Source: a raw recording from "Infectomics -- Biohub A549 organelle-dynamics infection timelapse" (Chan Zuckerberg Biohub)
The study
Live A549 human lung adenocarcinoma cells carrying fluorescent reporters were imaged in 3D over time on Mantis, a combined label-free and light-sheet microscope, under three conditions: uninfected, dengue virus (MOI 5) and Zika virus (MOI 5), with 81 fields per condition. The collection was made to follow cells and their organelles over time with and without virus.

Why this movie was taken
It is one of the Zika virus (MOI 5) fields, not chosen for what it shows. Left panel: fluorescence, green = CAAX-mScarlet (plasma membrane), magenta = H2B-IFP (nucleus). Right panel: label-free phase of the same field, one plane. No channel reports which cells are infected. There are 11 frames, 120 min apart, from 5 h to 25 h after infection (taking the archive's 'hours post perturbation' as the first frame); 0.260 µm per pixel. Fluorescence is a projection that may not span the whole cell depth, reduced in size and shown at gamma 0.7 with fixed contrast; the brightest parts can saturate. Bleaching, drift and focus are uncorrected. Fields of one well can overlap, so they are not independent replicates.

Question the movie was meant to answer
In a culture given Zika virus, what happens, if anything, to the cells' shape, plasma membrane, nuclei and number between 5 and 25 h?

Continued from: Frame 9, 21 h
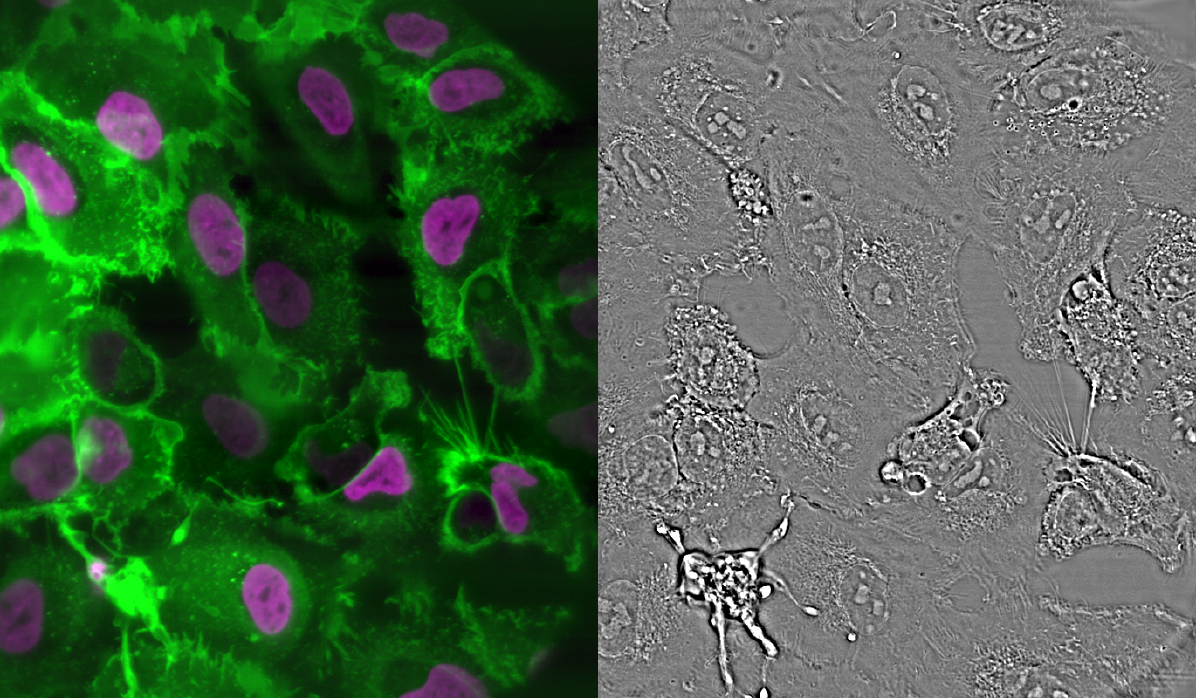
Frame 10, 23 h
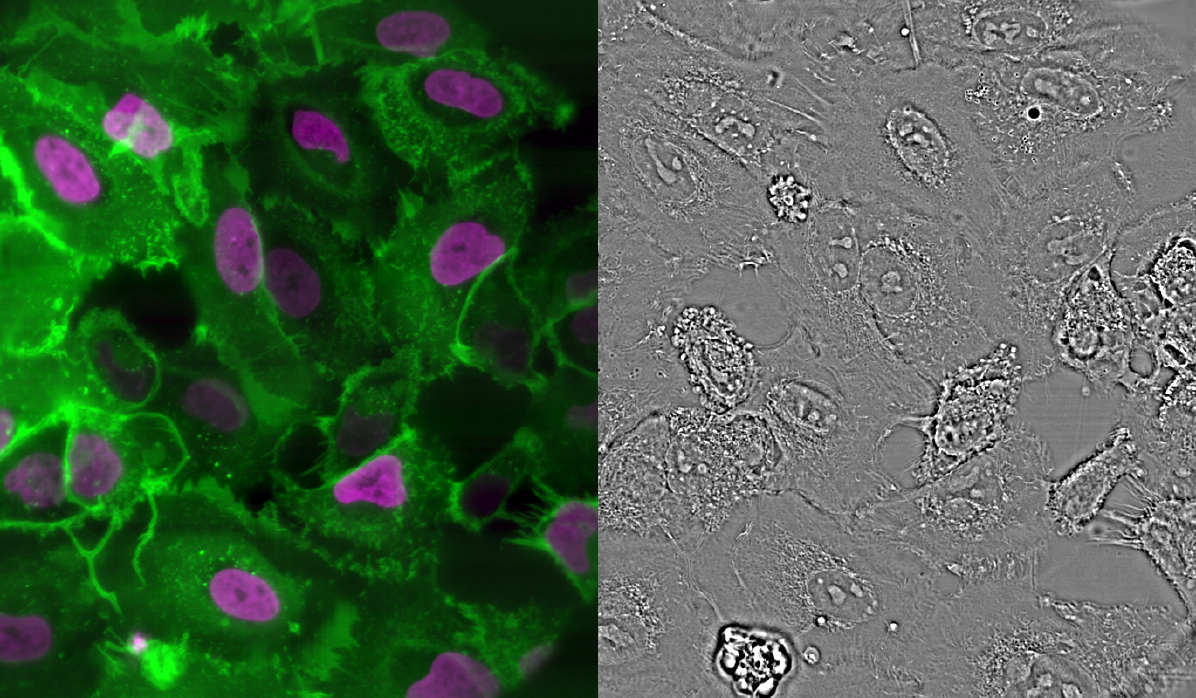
The dying lower-left cell completes its collapse by 23 h: it has become a compact, refractile, lobulated remnant about 20 µm closer to the field's edge, still with one condensed H2B piece. Long CAAX-rich strands stay behind over its neighbours, probably membrane left along old attachments. Nearby cells stay spread, and none has visibly engulfed it.

The hooked-nucleus cell has elongated and lost the large bulges at its ends, but it remains narrow, thick and granular, with small vacuole-like spots near the nucleus, so its recovery is at most partial. Its nucleus is now a notched oval facing the cluster of CAAX puncta. A centrosomal endosome/Golgi cluster fits this well, though Zika-remodelled ER could lie among it. The contracted H2B-dim cell above the left pair has a similar crescent nucleus around puncta, and the upper-central nucleus is newly comma-shaped.

At lower right, the migrating cell has pulled away from the H2B-dim cell, each keeping its nucleus, which favours overlap over cell-in-cell invasion. Cells at the right edge have contracted and look more refractile, from stress, movement or rounding.

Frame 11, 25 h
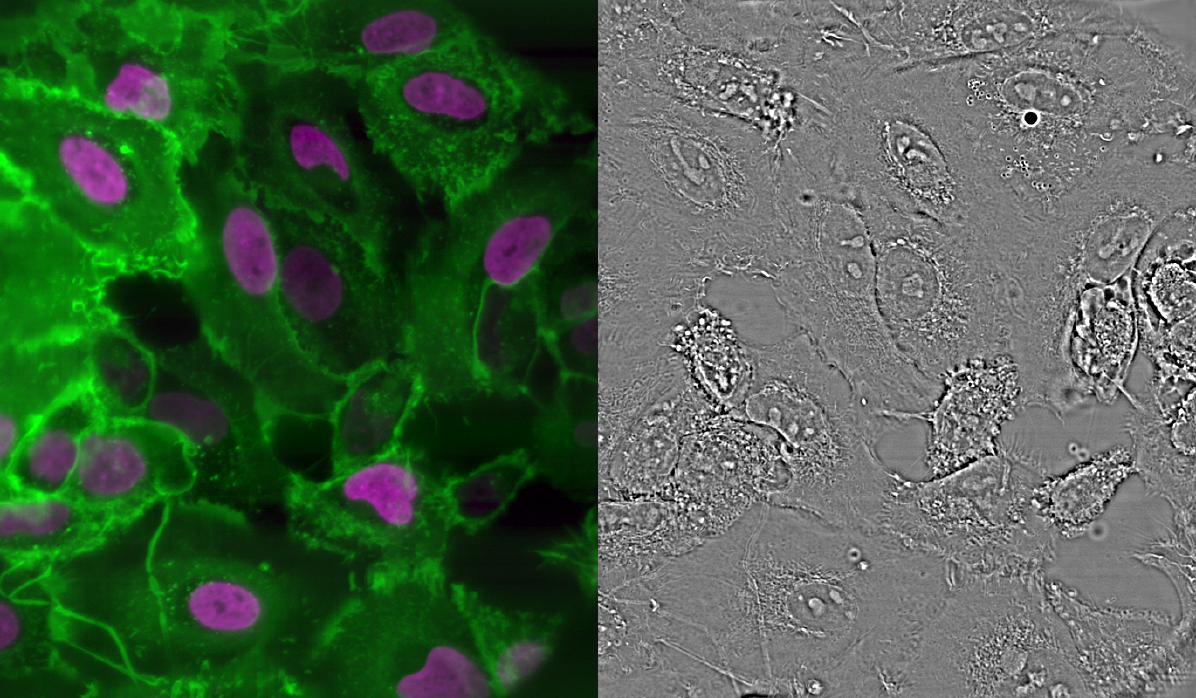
The culture mostly stays attached and motile at 25 h. The dead lower-left cell has slid almost out of the field: only a dark, steep arc like the remnant's rim remains at the bottom edge, with no H2B piece in view, so its final clearance cannot be followed. Its long CAAX-rich strands still lie across the neighbours, and nothing shows a neighbour engulfing it.

At the right, the contracted H2B-dim cell has become more crowded with rounded, vacuole-like bodies, the edge cells beside it remain compact, and the central hooked-nucleus cell is still thick and granular, so sustained stress now fits better than passing movement. Zika-induced vacuolation is possible but unproven. The larger neighbouring nucleus has relaxed from lobed to a smooth oval as its cell moved, and the wedge-shaped nucleus has rounded partly, both supporting reversible deformation. The upper-central nucleus stays notched.

The H2B-dim cell above the left pair has shrunk further, while the pair keeps its partition as a newcomer presses in below.

Over the 20 h, the field shows one clear death, that of its brightest reporter cell, several divisions, lasting contraction of a few H2B-dim cells and mostly reversible nuclear bending, without general loss of adhesion. Without an infection marker, these cannot be attributed to Zika.

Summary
A549 cells keep an epithelial culture going by crawling on actin-driven margins, dividing and remaking contacts; CAAX-mScarlet follows their membrane and H2B-IFP their chromatin. Zika, known from other work to replicate on remodelled ER, would have to be inferred from cell shape. At 5–9 h, probable young daughters spread and smoothed their nuclei, and an upper-right cell probably divided by 7 h. From 11 to 15 h, the cells migrated into the gaps, making a more continuous sheet. Several cells contracted and re-spread, and one nucleus bulged up at 15 h without becoming denser, then flattened by 17 h. The central pair separated by 17 h, and a probable division followed at the right at 17–19 h. The CAAX-bright cell, the strongest reporter expresser, collapsed with condensed chromatin by 19 h and shrank to a remnant that had mostly left the field by 25 h. Other nuclei bent beside neighbours or CAAX puncta, many reversibly. By 25 h, several H2B-dim cells were compact and granular, including the hooked-nucleus cell, which had contracted by 19 h and only partly recovered.

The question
The movie answers this partly. It describes the exposed culture but, lacking an infection marker, cannot show what Zika caused. Most cells stayed spread, with continuous membrane and intact nuclei (5, 15 and 25 h). The membrane-covered area rose from about 70% to 83% and visible nuclei from about 17 to 25, through division and probably also migration, so the exposed culture could still proliferate. One cell clearly died, probably by apoptosis (19–23 h). Nuclear bending was scattered and often reversible (15–23 h). Late contraction with vacuole-like bodies (19–25 h) is the best candidate infection effect. Two other Zika fields of this well also had dying or ballooned cells at 21–25 h. Three uninfected fields had notched nuclei, rounding with division and small refractile remnants, but in the late frames compared (19–25 h) no similar group of lastingly compact cells. That leans toward infection, but these are few fields from one well per condition, and crowding or other stress could explain it.

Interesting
1. The cells compact and granular at 25 h are mostly H2B-dim, yet the one clear death was the brightest reporter cell, so reporter level does not simply predict damage. Low expressers may be less healthy or more susceptible, or infection may reduce reporter synthesis; some were already dim by 11 h, which weakens the last idea. The association is moderately convincing, its cause unknown. Test by tracking H2B intensity against viral envelope staining in infected and control wells.

2. Several nuclei notch around CAAX puncta, most persistently in the hooked-nucleus cell (15–21 h). This could be a centrosomal endosome/Golgi cluster, a viral compartment or outside pressure. In A549, Zika replication vesicles cluster at the microtubule-organizing centre (PMC13288479), so the first two would share one place. I am confident of the bending, not its source. Stain dsRNA, NS3, ER, Golgi and pericentrin after live tracking.

3. The upper-right cell was filled with refractile vesicles at 11–15 h and had re-spread with an intact nucleus by 21 h, suggesting that heavy vesiculation need not commit a cell to death. Its identity is fairly sure, as it can be followed in every frame. Image more often with lysosome, lipid-droplet and caspase reporters.

